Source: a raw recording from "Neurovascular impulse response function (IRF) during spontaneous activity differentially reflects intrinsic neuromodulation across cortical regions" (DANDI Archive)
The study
The authors use widefield imaging of dorsal cortex in awake, head-fixed mice to ask whether the coupling between spontaneous neuronal activity and blood changes depends on neuromodulators and arousal.

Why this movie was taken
It is one of many resting-state recordings, with no stimulus; this excerpt was not chosen for its content and may be uneventful. Female Thy1-jRGECO1a mouse Thy1_302, implanted cannula, window over one hemisphere, anterior up (the picture may be rotated or mirrored). Left: population neuronal calcium (jRGECO1a). Middle: norepinephrine (GRAB-NE sensor). Right: total haemoglobin, i.e. blood volume, from reflected light. Same field in all panels; brighter means above that pixel's clip median, darker below. Clip 0-54 s, 181 frames, about 0.3 s apart; in the middle and right panels every second frame is interpolated. Single cells are not resolved. Fluorescence was corrected for haemoglobin absorption, but vessel artefacts can remain; motion and bleaching were not corrected for this clip. Spatial scale not recorded. Separate records show most body movement at about 16-22 s and 50-54 s, with less at 28-32 s; the pupil was widest at about 18-24 s and 30-32 s.

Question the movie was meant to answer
How do calcium, norepinephrine and blood volume vary across the cortex and over time during spontaneous activity, and how do they relate to each other and to arousal?

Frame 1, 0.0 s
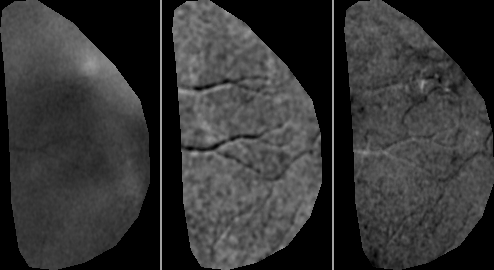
The dorsal cortex of this awake mouse combines three interacting systems. Excitatory neurons expressing jRGECO1a report their pooled calcium, a proxy for local spiking and synaptic drive. Locus coeruleus axons, which branch widely through cortex, release norepinephrine that GRAB-NE detects at the cell surface. Pial and penetrating vessels set the total haemoglobin signal as they widen or narrow. From other work, active neurons and astrocytes dilate arterioles within about a second or two, while norepinephrine both raises neuronal excitability and can constrict vessels, so arousal may change how faithfully blood volume follows activity. With no stimulus given, this recording tests that relation using the animal's own fluctuations.

At the start the cortex appears to be in a fairly quiet state, before the main movement bout. Neuronal calcium is low over central and posterior cortex but higher anteriorly, peaking in an anterolateral focus, probably frontal or motor territory, so activity is regional rather than global. Norepinephrine is nearly uniform and near its typical level; the dark branches there follow vessels and are probably residual absorption or motion, not local transmitter loss. Blood volume is modestly low throughout, with no broad anterior rise matching the calcium, although one frame cannot reveal a delayed response.

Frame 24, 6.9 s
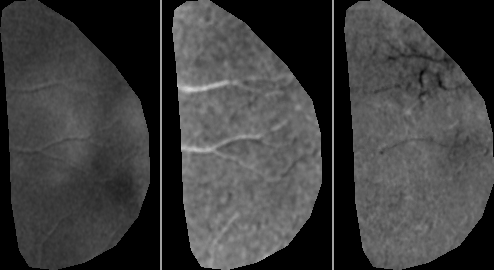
The cortex is producing brief, shifting bouts of local activity rather than a sustained change of state. After the anterolateral focus, calcium rises posteriorly, then around a central focus at 1.2 s, then narrows to posterolateral patches at 2.1-3.0 s. It is low over most of the hemisphere from 3.6 to 5.7 s, apart from a small anterolateral rise at 4.8 s, and a second central burst peaks at 6.6 s before halving by 6.9 s. Such patches probably reflect shifting recurrent drive within connected areas.

Blood volume dips across the whole hemisphere at 3.0 s, probably after the early bursts end. Lateral tissue refills first, by 4.2 s, about 1-2 s after its calcium. Anterior tissue stays low until 3.6 s, following the near absence of local calcium at 2.4-3.3 s, and refills at 5.4-6.0 s, about 1 s after its own small rise. Both fit delayed local coupling.

Norepinephrine shows no sustained rise. A bright ring around central and frontal cortex appears with the blood dip and fades as blood returns, so imperfect haemoglobin correction is likelier than patterned release. Vessel lines that flip from dark to bright also suggest artefact.

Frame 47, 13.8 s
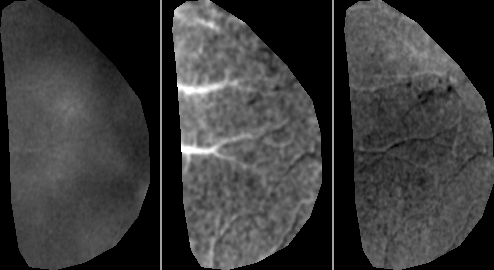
Cortical excitation stays local and alternates mainly between two lateral territories until a broader recovery near the end. Posterolateral neurons raise calcium sharply at 8.1 s, over a weak central rise, and again at 10.2 s, the second time while most of the hemisphere is very low. The anterolateral population becomes the main focus at 11.7-12.6 s, and by 13.8 s moderate activity spreads over central and medial cortex. The repeated sites suggest locally connected assemblies, possibly sensory and frontal-motor, recruited in turn.

Blood volume dips broadly at 7.8 and 10.8 s, while many arterioles probably share a rise in tone. Local coupling shows within this: posterolateral tissue is relatively blood-rich at 11.4-12.6 s, and anterolateral tissue from 13.2 s, each about 1-2 s after its calcium focus. Central blood volume stays low at 13.8 s despite renewed calcium there, probably still reflecting the preceding quiet.

Tissue norepinephrine signal drifts down after 7.8 s to a low at 12.6 s, then recovers partly. The vessels' paired dark and bright edges suggest small brain movements, so their brightening does not show norepinephrine release.

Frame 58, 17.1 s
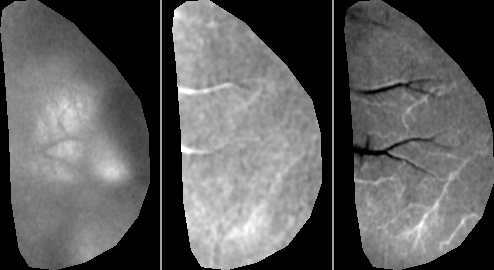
The cortex shifts from alternating local bouts into an aroused, movement-associated state. Posterolateral neurons fire once more at 14.4 s, then calcium falls to a low level almost everywhere by 15.0 s. Posterior cortex, probably visual, activates first at 15.3 s and fades by 16.2 s. By 16.5 s, near movement onset, central and lateral populations join, and by 17.1 s they form strong foci, probably limb and whisker sensorimotor areas driven by motor commands and sensory feedback.

Norepinephrine signal rises across nearly the whole hemisphere between 16.2 and 16.8 s and is clearly raised by 17.1 s, as expected if the locus coeruleus is recruited with arousal. Its posterior peak overlies brightening vessels, so it may be partly haemodynamic.

Branching posterior vessels, probably arterioles, begin to fill at 16.2-16.8 s, about 1 s after the local calcium, and more widely by 17.1 s, suggesting dilation. Central tissue blood volume still lags its calcium. Two large medial veins darken at 16.5-16.8 s with little bright edging. An early loss of blood from large draining veins at movement onset is known in awake mice (PMC11931294), although brain movement could contribute.

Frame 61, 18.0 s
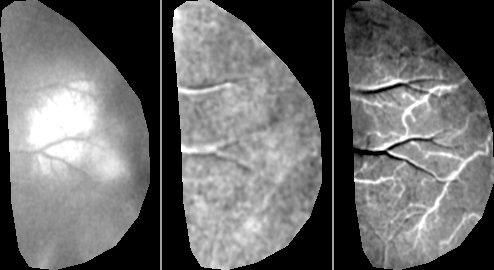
The movement-related response is concentrating in the central cortex, and arterial dilation is catching up. Calcium climbs steeply there to the top of the display range by 18.0 s, while most other cortex stays moderate, so this looks like sustained drive to probable limb sensorimotor populations rather than uniform arousal. The lateral focus hesitates at 17.4 s, then climbs to its own peak at 18.0 s. A small patch behind the central focus peaks slightly earlier, at 17.4 s, so body-part territories may be recruited at slightly different times.

Norepinephrine signal is highest at 17.4 s, then falls back by 18.0 s even though movement continues. This fits a brief locus coeruleus burst, but incompletely corrected absorption from rising blood volume could exaggerate the decline.

Surface arterioles become much richer in blood at 17.4-18.0 s, about 1-1.5 s after central calcium began rising. Frontal blood volume falls, possibly through noradrenergic constriction or redistribution of blood. The large veins now show strong paired bright and dark edges, so brain movement contributes to their appearance here. It does not explain away the plainer darkening at movement onset, and real venous volume loss remains possible.

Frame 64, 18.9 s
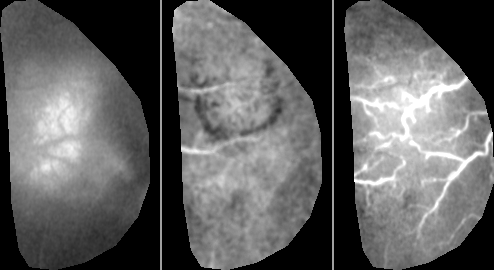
The central cortex's movement-related activation is easing while its blood supply is still increasing. Calcium stays near the display ceiling in central cortex until 18.6 s, with a brief dip at 18.3 s, then drops by 18.9 s to about two thirds of its peak in a fragmented focus. Posterior and frontal populations fall further. Recurrent drive is probably waning, or inhibition catching up, but central neurons remain strongly active.

The central arterioles keep gaining blood and look wider, and the tissue between them becomes blood-rich, extending the response from surface vessels into the probable capillary bed. This territory overlaps the calcium focus and follows it by about 1 s, good evidence for local coupling. Frontal blood volume partly recovers as the paired edges along the large veins vanish, so motion probably contributed to the earlier frontal fall.

Norepinephrine signal shows no renewed rise. A low-signal ring becomes clear at 18.3 s and deepens around the blood-rich centre, on the outline of the bright ring seen at 3.0 s when blood volume was low. This inverse link to blood volume makes residual haemoglobin absorption along a fixed boundary likelier than patterned locus coeruleus release.

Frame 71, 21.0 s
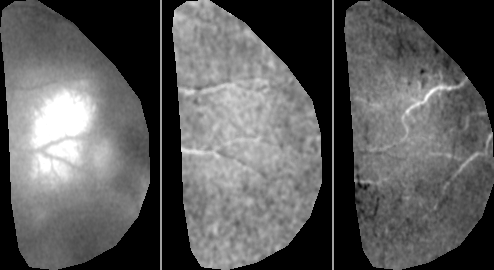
The central cortex's drive weakens and then surges into a second strong burst. Calcium in these probable limb sensorimotor populations falls to about a third of its peak by 19.8 s without returning to rest, rises again with a lateral focus by 20.4 s, and reaches the display ceiling at 21.0 s, while frontal cortex stays low. Renewed motor drive and sensory feedback are likely, as this falls within the movement bout.

The arterioles are relaxing back from the first response. They stay strongly filled through 19.8 s, then narrow as the tissue between them loses blood by 20.4 s. At 21.0 s central blood volume is at its lowest between the two bursts, though still above its median. This reduced filling beside intense calcium fits a delayed response to the lull, not necessarily uncoupling.

The norepinephrine signal dims, most posteriorly, at 19.2-19.8 s, then rises broadly by 20.4 s. A second locus coeruleus burst could also promote constriction, but the low-signal ring vanishes as blood volume falls, strengthening the absorption explanation and leaving the size of true release uncertain. Paired vessel edges at 20.4 s indicate brain movement.

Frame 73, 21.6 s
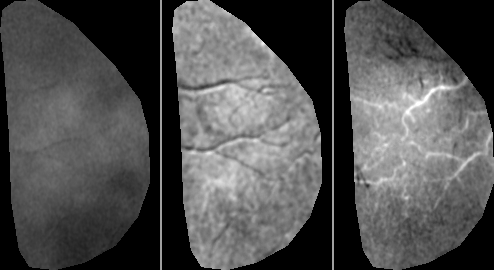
The central neurons end their second burst abruptly while its vascular response is just building. Calcium falls from the display ceiling at 21.0 s to about two thirds of that at 21.3 s, then to about a quarter by 21.6 s, still above rest in the central territory but low elsewhere. The lateral population briefly holds and broadens at 21.3 s, so it declines slightly later. Such a fast, widespread fall probably means firing dropped steeply, through inhibition or loss of shared drive, as jRGECO1a itself takes a few hundred milliseconds to decay.

Arterioles and the central tissue between them gain blood again by 21.6 s, roughly 1-1.5 s after this burst began, supporting delay rather than uncoupling at 21.0 s. Frontal tissue, with little calcium response, stays blood-poor, though some of its dark vessel lines may be motion.

Norepinephrine signal stays raised centrally without rising further, edges up posteromedially and falls posteriorly, so continuing release is possible but no new burst is clear. A faint low-signal rim returns around the centre and vessels flip to dark as blood volume rises, so haemoglobin absorption or motion remains mixed in.

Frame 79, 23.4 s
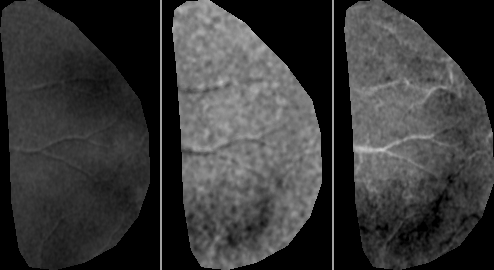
The cortex is leaving its movement state: neurons fall quiet first, then arterioles relax while larger draining vessels still carry the blood. Central populations rebound briefly at 22.2 s in several small foci, followed by a posteromedial focus at 22.5 s and a lateral one at 22.8 s. By 23.4 s calcium is low almost everywhere, as expected when motor drive and sensory feedback stop, although the pupil is still near its widest.

Arterioles and central tissue are richest in blood around 22.2 s, then fade. The large medial branching vessels, probably veins, fill by 22.2 s and remain blood-rich at 23.4 s, suggesting downstream passage of the arterial response. The posterolateral arteriole goes from blood-rich to blood-poor as posterior tissue darkens, probably constricting beyond simple recovery.

Norepinephrine signal, broadly raised at 22.5 s, falls mainly posteriorly. There it drops together with blood volume, the opposite of uncorrected absorption; clearance or overcorrection could explain it. Earlier noradrenergic release may have promoted constriction, but this is unproven.

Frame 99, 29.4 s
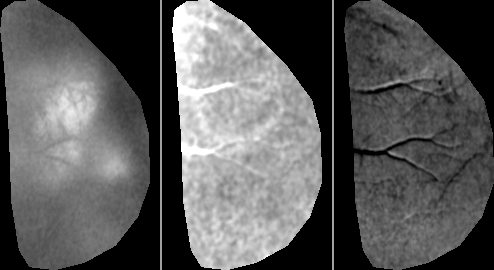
The cortex rests for about five seconds, then re-enters a movement-associated state. Calcium stays low almost everywhere through 28.8 s, apart from weak, shifting anterolateral, lateral and central-medial foci, probably small local assemblies. Central and lateral foci appear at 29.1 s and are strong by 29.4 s on a moderate hemisphere-wide rise, within the second movement bout. This repeats the earlier sensorimotor pattern, suggesting the same circuits are recruited again.

Norepinephrine signal fluctuates without a sustained rise to 28.8 s, then jumps across the hemisphere with the calcium, consistent with a new locus coeruleus burst. Its anteromedial peak and vessel brightening are less trustworthy, because the large veins abruptly darken with some paired edges. Brain movement is likely there, and early venous emptying at movement onset is possible.

Posterior blood volume recovers by 24.6 s, dips at 26.4 and 27.6 s, and recovers again. Norepinephrine signal there follows these swings, so overcorrection now looks likelier than transmitter clearance for the 23.4 s drop. Large veins slowly lose their extra blood. Central tissue has not yet gained blood at 29.4 s, only 0.3 s after calcium began to rise, as a delayed response predicts.

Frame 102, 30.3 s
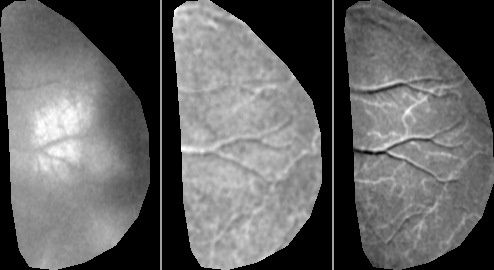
Neurons in the central cortex are sustaining their movement-associated drive, and arterioles are now dilating in response. Calcium holds near its level from 29.7 s in the main central focus and spreads to its rear part, so the probable limb sensorimotor populations dominate by 30.3 s. The lateral focus loses its sharp peak by 29.7 s, a brief recruitment, while posterior cortex climbs to nearly half the central level.

The arterioles crossing central cortex are clear at 30.0 s and blood-rich by 30.3 s, about 1 s after calcium began rising, although interpolation blurs the timing. Tissue between them gains less, so dilation again appears in surface vessels first. Posterior arterioles fill too, and the posterolateral one switches from blood-poor to blood-rich. Calcium along its course has been well above rest since 29.4 s, so local coupling could drive it, with arousal-related or conducted dilation as possible additions. The large veins keep their paired edges, so displacement still obscures their volume.

Norepinephrine signal stays broadly raised through 30.0 s, then eases as blood volume increases. A short locus coeruleus burst is plausible, but absorption could exaggerate the decline, and the bright vessel pattern is not evidence of release.

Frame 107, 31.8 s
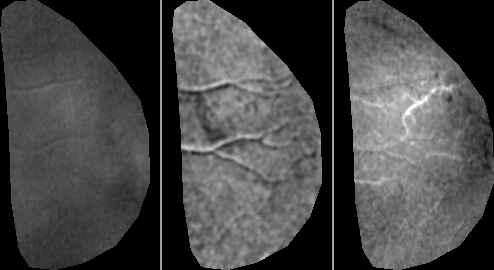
The cortex is ending its second movement-associated episode as it did the first: neurons fall quiet before the arterioles relax. Central drive comes in pulses, with calcium dipping at 30.6 s, rebounding in the anterior part of the territory at 30.9 s, then shrinking to a small core beside a lateral focus by 31.5 s. By 31.8 s calcium is low almost everywhere, as expected if motor drive and feedback cease, although the pupil is still wide.

Arterioles fill until about 30.9-31.2 s and tissue around the central ones gains blood. By 31.8 s the posterior arterioles have largely faded, but the main central one remains blood-rich, so recovery is slowest near the strongest recent activity.

Norepinephrine signal eases overall, consistent with release subsiding. A dark arc returns along the medial and posterior edge of the active territory while central blood volume is high, on part of the outline of the earlier ring. It does not trace the fullest arteriole, so it probably marks a fixed boundary where haemoglobin correction fails rather than absorption by one vessel. Local transmitter loss is less likely, and a metabolic fluorescence change is not excluded.

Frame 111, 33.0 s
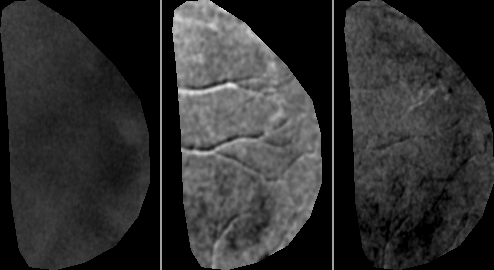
The cortex goes beyond recovery into a widespread low-blood-volume state after the second movement episode. Neuronal calcium keeps falling, lowest posteriorly at 32.4-32.7 s. A lateral population fires briefly at 32.7 s and has largely faded by 33.0 s, probably a small local assembly; its vascular response, if any, is not yet due.

The central arteriole fades steadily. By 33.0 s tissue blood volume is below its median almost everywhere, most strongly posteriorly, and the posterolateral arteriole has turned blood-poor, much as at 23.4 s. This repeated undershoot suggests active constriction following lost neuronal drive, perhaps aided by earlier norepinephrine, though that is unproven.

Norepinephrine signal rises briefly across the hemisphere at 32.4 s, then falls by 33.0 s, most strongly posteriorly, where it again tracks blood volume and overcorrection is likely. It stays raised anteriorly. The medial-posterior arc fades and turns slightly bright as blood volume drops, supporting a haemodynamic origin. Paired vessel edges at 33.0 s indicate renewed motion.

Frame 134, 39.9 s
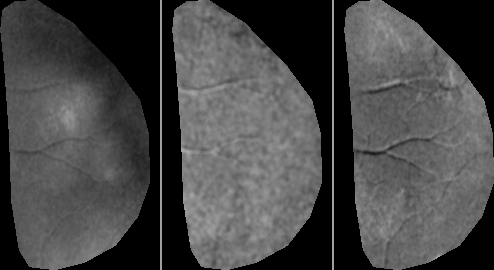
The cortex sinks to its lowest blood volume of the clip so far, then refills and returns to resting dynamics. At 33.6 s tissue blood volume is about 2 uM below its median across the hemisphere, and the large veins stay low at 34.2 s. It recovers by 34.8 s, when the posterolateral arteriole is again blood-rich. Only weak calcium foci precede this, so vessel relaxation after constriction probably dominates. At the trough a bright ring surrounds central and frontal cortex in the norepinephrine panel, reversing the earlier dark ring and favouring imperfect haemodynamic correction over release.

Small populations then fire in turn: posterolateral neurons strongly at 35.1 s, lateral ones at 36.0 s, central ones at 36.3 s, anterolateral ones at 36.9-37.5 s and posterolateral ones again at 38.7 s. Local coupling reappears when anterolateral tissue becomes relatively blood-rich at 38.4-39.0 s, about 1.5 s after its calcium, despite a general blood dip.

By 39.9 s central territory is active over moderate posterior activity. A modest movement is recorded from about 40 s, so this probable limb sensorimotor activation cannot safely be called activity at rest. Norepinephrine signal stays near or below its median after 34.8 s, fitting lower arousal.

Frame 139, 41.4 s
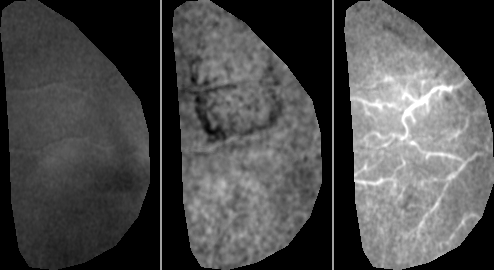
The central cortex completes a short burst and its arterioles dilate strongly, so robust coupling does not need a long movement episode. Some movement does accompany it: body movement averaged over 40-42 s is close to that of the second bout, and whisking rises too. Calcium peaks centrally at 40.2 s, recruits a patch behind it and then a lateral focus by 40.5 s, and fades front to back until nearly all populations are low at 41.4 s. This order suggests drive passing between linked sensorimotor territories. Displaced vessel edges at 40.2-40.8 s fit the movement.

The central arteriole appears faintly at 40.5 s and then fills and widens rapidly, still increasing at 41.4 s after firing has collapsed. Central tissue gains more blood than in the second movement episode but less than in the first. Medial and posterior branches join in, some beyond the strongest calcium, probably through weaker local activity or conducted or arousal-related dilation.

Norepinephrine signal rises modestly at 40.2-40.8 s, perhaps a brief release with the movement, then falls anteriorly. The dark ring returns around the active territory with rising blood volume, again favouring imperfect haemodynamic correction, although it does not trace the arterioles.

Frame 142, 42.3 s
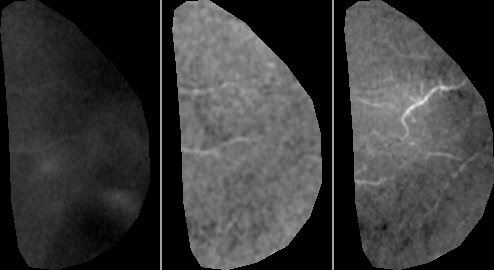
The central arterioles pass their peak and relax within a second, while neurons fall into a deeper quiet. One posterolateral population fires sharply at 41.7 s and is nearly silent by 42.0 s, probably a local assembly escaping the wider shutdown. By 42.3 s calcium is very low, especially posteriorly, with only weak medial and posterolateral patches.

Blood leaves the posterior and medial branches first, and posterior tissue drops below its median, while the main central arteriole stays blood-rich. As after movement, recovery is slowest near the strongest recent firing. The rapid posterior fall suggests vessel tone returning, perhaps with active constriction, though the posterolateral arteriole has not yet turned blood-poor. Any dilation from the 41.7 s focus is not yet due.

Norepinephrine signal evens out as the dark ring dissolves alongside tissue blood loss, again favouring imperfect haemodynamic correction. It rises slightly anteriorly and falls posteriorly with blood volume, so neither change is secure evidence of release or clearance; the bright lines follow large vessels.

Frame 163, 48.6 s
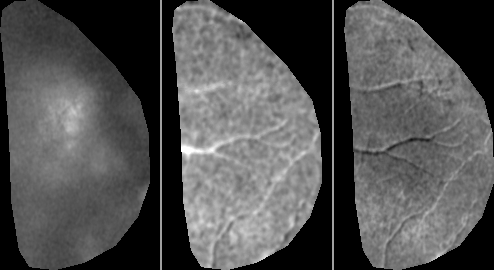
The cortex repeats its post-burst vascular cycle: blood volume undershoots, refills, and then the sensorimotor network activates again. The central arteriole is nearly spent by 43.2 s, when posterior tissue is strongly blood-poor, much as around 23.4 and 33.0 s. These deep undershoots each follow a neuronal burst. Shallower blood minima, such as the one at 46.2 s, come every 3-6 s or so, so slow vasomotion, reported as irregular and transient in awake mice (PMC12361817), may also contribute, but no fixed rhythm is evident.

Central and anterior neurons raise calcium moderately at 44.4 s. Tissue blood volume rises slightly and briefly at 45.0 s, without clear arteriolar filling, and is low again by 45.6 s, so the drive may have been too weak or short for a full response. Small posterior and posterolateral foci fire at 45.9-46.5 s, and blood volume there rises by 47.4 s as the posterolateral arteriole fills. Delayed local coupling and relaxing vessel tone could both contribute.

Central calcium is strong again at 48.6 s over a hemisphere-wide rise, with its vascular response probably still pending. Norepinephrine signal rises broadly too, perhaps arousal preceding the 50 s movement; displaced vessel edges make its bright lines untrustworthy.

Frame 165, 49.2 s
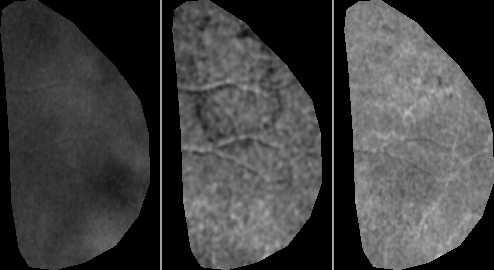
The central cortex ends another short burst just as its blood volume starts to rise. Calcium in the central population weakens by 48.9 s while a lateral territory stays moderately active. By 49.2 s calcium is low almost everywhere, lowest posterolaterally, with only a weak posterior-lateral focus left. Loss of shared drive or widespread inhibition probably caused this, and it comes before the main recorded movement bout.

Blood volume changes in the opposite direction: central tissue fills, and fine central vessels, probably arterioles, begin to appear. This fits the delayed dilation expected from the burst. Frontal and posterior tissue is also blood-rich, but it was already so before the burst, so this wider filling is not a new response to it.

Norepinephrine signal falls broadly as tissue blood volume rises, and the dark ring returns around the central territory before its arterioles are strongly filled. The speed favours imperfect haemodynamic correction or motion over transmitter clearance alone, weakening the earlier reading of the 48.6 s rise as pre-movement arousal.

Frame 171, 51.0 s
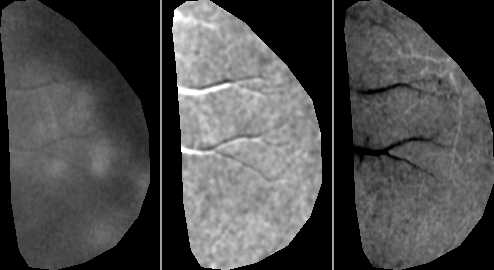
The cortex enters its third movement-associated state after a vascular response that was cut short. Fine central arterioles from the 48.6 s burst remain faint to 49.8 s, then vanish as tissue blood volume drops to a low at 50.4 s, deepest laterally. Lost neuronal drive, perhaps with active constriction, could explain this. It comes only about 4 s after the previous broad minimum at 46.2 s, so a fixed 10 s vasomotion rhythm is not supported.

Calcium is lowest at 50.1 s, then rises over central and medial cortex, with two probable sensorimotor foci by 51.0 s, while lateral frontal cortex stays quiet. Anterolateral vessels, probably arterioles, fill within about 0.6 s, outside the main calcium foci, suggesting arousal-related or conducted dilation.

Large medial veins darken at movement onset with little bright edging, as at 16.8 s. This resembles the early blood loss from large draining veins reported when awake mice start to move (PMC11931294), though displacement may contribute. Norepinephrine signal surges hemisphere-wide at 50.7-51.0 s. Tissue blood volume rises too, so uncorrected absorption cannot explain it; locus coeruleus release is plausible, with overcorrection possibly contributing.

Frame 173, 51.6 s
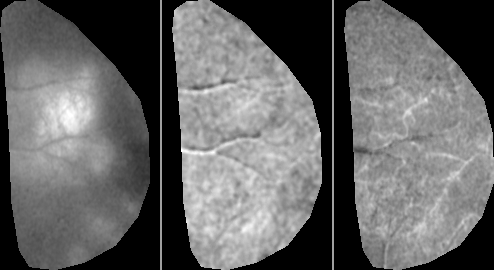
The central cortex now dominates the third movement-associated state, and its arterioles are beginning to respond. Calcium in the probable limb sensorimotor populations climbs to about 11% by 51.6 s, below the levels of the first bout, while the posterior-lateral focus merges into a moderate surround and lateral cortex stays low. As in both earlier bouts, the strongest drive is in this network rather than uniform.

Tissue blood volume rises broadly, and the central arteriole becomes clearly blood-rich about 1 s after local calcium began to rise. The posterolateral arteriole also fills. Calcium along its course is moderately raised, so local coupling may contribute alongside arousal-related or conducted dilation.

The anterolateral lines seen at 51.0 s lose contrast because the tissue around them fills; the vessels themselves keep their blood, so their dilation remains a fair reading. The large veins brighten back toward their median within 0.6 s, so their darkening was brief, whether from early venous emptying or displacement.

Norepinephrine signal stays raised but eases around the veins and laterally, consistent with a short locus coeruleus burst, though rising blood volume could exaggerate local falls.

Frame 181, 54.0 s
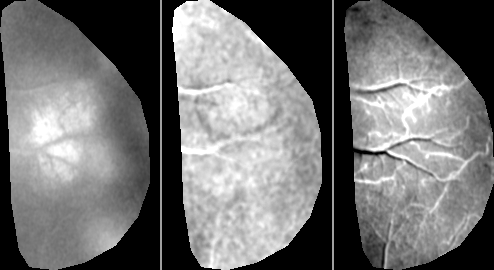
The central cortex pulses through its third movement episode and drives strong arteriolar filling that is second only to the first bout. Calcium in the probable limb sensorimotor populations drops to under half of its 51.6 s peak by 52.2 s without reaching rest, climbs to the display ceiling by 52.8 s, weakens by 53.7 s, then rebounds at 54.0 s, most in medial foci. Cortical drive is therefore repeatedly renewed rather than held steady.

Tissue blood volume falls to 52.8 s, most in frontal cortex, while the central arteriole stays blood-rich. Noradrenergic constriction elsewhere or displacement could contribute, as strong vessel edges indicate movement. About 1 s after the new burst, this arteriole and its fine branches fill intensely and look wider, with surrounding tissue following, again supporting delayed local coupling that is still building when the clip ends.

Norepinephrine signal dips at 52.2 s, then rises broadly to its highest level by 54.0 s, consistent with renewed locus coeruleus release. The frontal rise mirrors low blood volume, so absorption is suspect there; elsewhere both signals rise, leaving release or overcorrection. The returning central dark ring shows haemodynamic contamination probably persists.

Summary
In this awake mouse, excitatory neurons fire in regional bursts, central blood volume follows by about 0.6-0.9 s at half-rise and peaks up to about 1.2 s later, and arousal probably adds norepinephrine from locus coeruleus axons. Until about 15 s, small lateral, frontal and brief central populations (1.2, 6.6, 13.8 s) took turns. During movement (16-22 s, 28-32 s and 50-54 s), central neurons, probably limb sensorimotor, dominated in renewed pulses. At 18.9 s their calcium was already falling while tissue blood was still rising. A short burst at 40-41 s, with a brief movement, was also followed by strong dilation; at 42.3 s neurons were quiet but the main central arteriole remained full.

Blood volume often fell below its median after bursts, most posteriorly (23.4, 33.6, 43.2 s), then refilled. Large medial veins darkened briefly at movement onset (16.8, 51.0 s), resembling early venous blood loss reported in other mice (PMC11931294), though brain movement may contribute. Norepinephrine signal rose broadly near movement (16.8, 29.4 and 51.0 s onward), plausibly through release, but haemodynamic and motion artefacts contaminate it.

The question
The movie answers this partly. Calcium is regional, fast and strongest centrally during movement. Central blood volume follows it closely with a delay (17-19, 29.4-30.6, 40-41.4 and 52.5-54.0 s), posterior blood volume less closely, and frontal blood volume hardly at all. Refilling at 34.8 s exceeds the preceding activity, and a moderate burst at 44.4 s brings only a slight, brief blood rise. Norepinephrine signal is broader and rises with movement and pupil, but its size is insecure: in a control mouse with a sensor that cannot respond to norepinephrine, the signal swung over a similar range and rose during movement at the clip's end. Whether norepinephrine alters coupling remains unanswered: movement, calcium and arousal rise together, and one 54 s clip offers few events. The 40-42 s burst shows that a long movement episode is not required, but not that coupling is independent of movement.

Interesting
1. The brief 40 s burst raised central blood volume more (about 3.2 uM) than the longer second movement episode (about 2.3 uM), although its calcium peak was slightly lower. The higher norepinephrine signal at 30 s could mean constriction limiting that response; starting vessel tone or motion could also explain it. Fairly sure of the sizes, unsure of the cause, because the first bout combined high norepinephrine signal with the largest response. Test: compare calcium-matched bursts in long recordings with and without local adrenergic blockers, measuring arteriole diameter by two-photon imaging.

2. Posterior cortex repeatedly becomes blood-poor after bursts. This could be noradrenergic constriction, lost neuronal drive or slow vasomotion. Fairly sure of the pattern; blood minima come at irregular 3-6 s intervals, which argues against a fixed rhythm. Test: longer recordings, burst-triggered averages and local adrenergic blockers.

3. A ring in the norepinephrine signal keeps one outline around central and frontal cortex: dark when blood volume is high (18.9, 41.4, 54.0 s) and bright when it is low (3.0, 33.6 s). It recurs in another recording of this mouse, again inverse to blood volume. Imperfect haemoglobin correction along a fixed boundary, perhaps of sensor expression or the window, is likeliest; patterned transmitter release is least likely. Quite sure it recurs, unsure what the boundary is. Test: map baseline sensor fluorescence, and repeat with a ligand-insensitive GRAB mutant in this preparation.

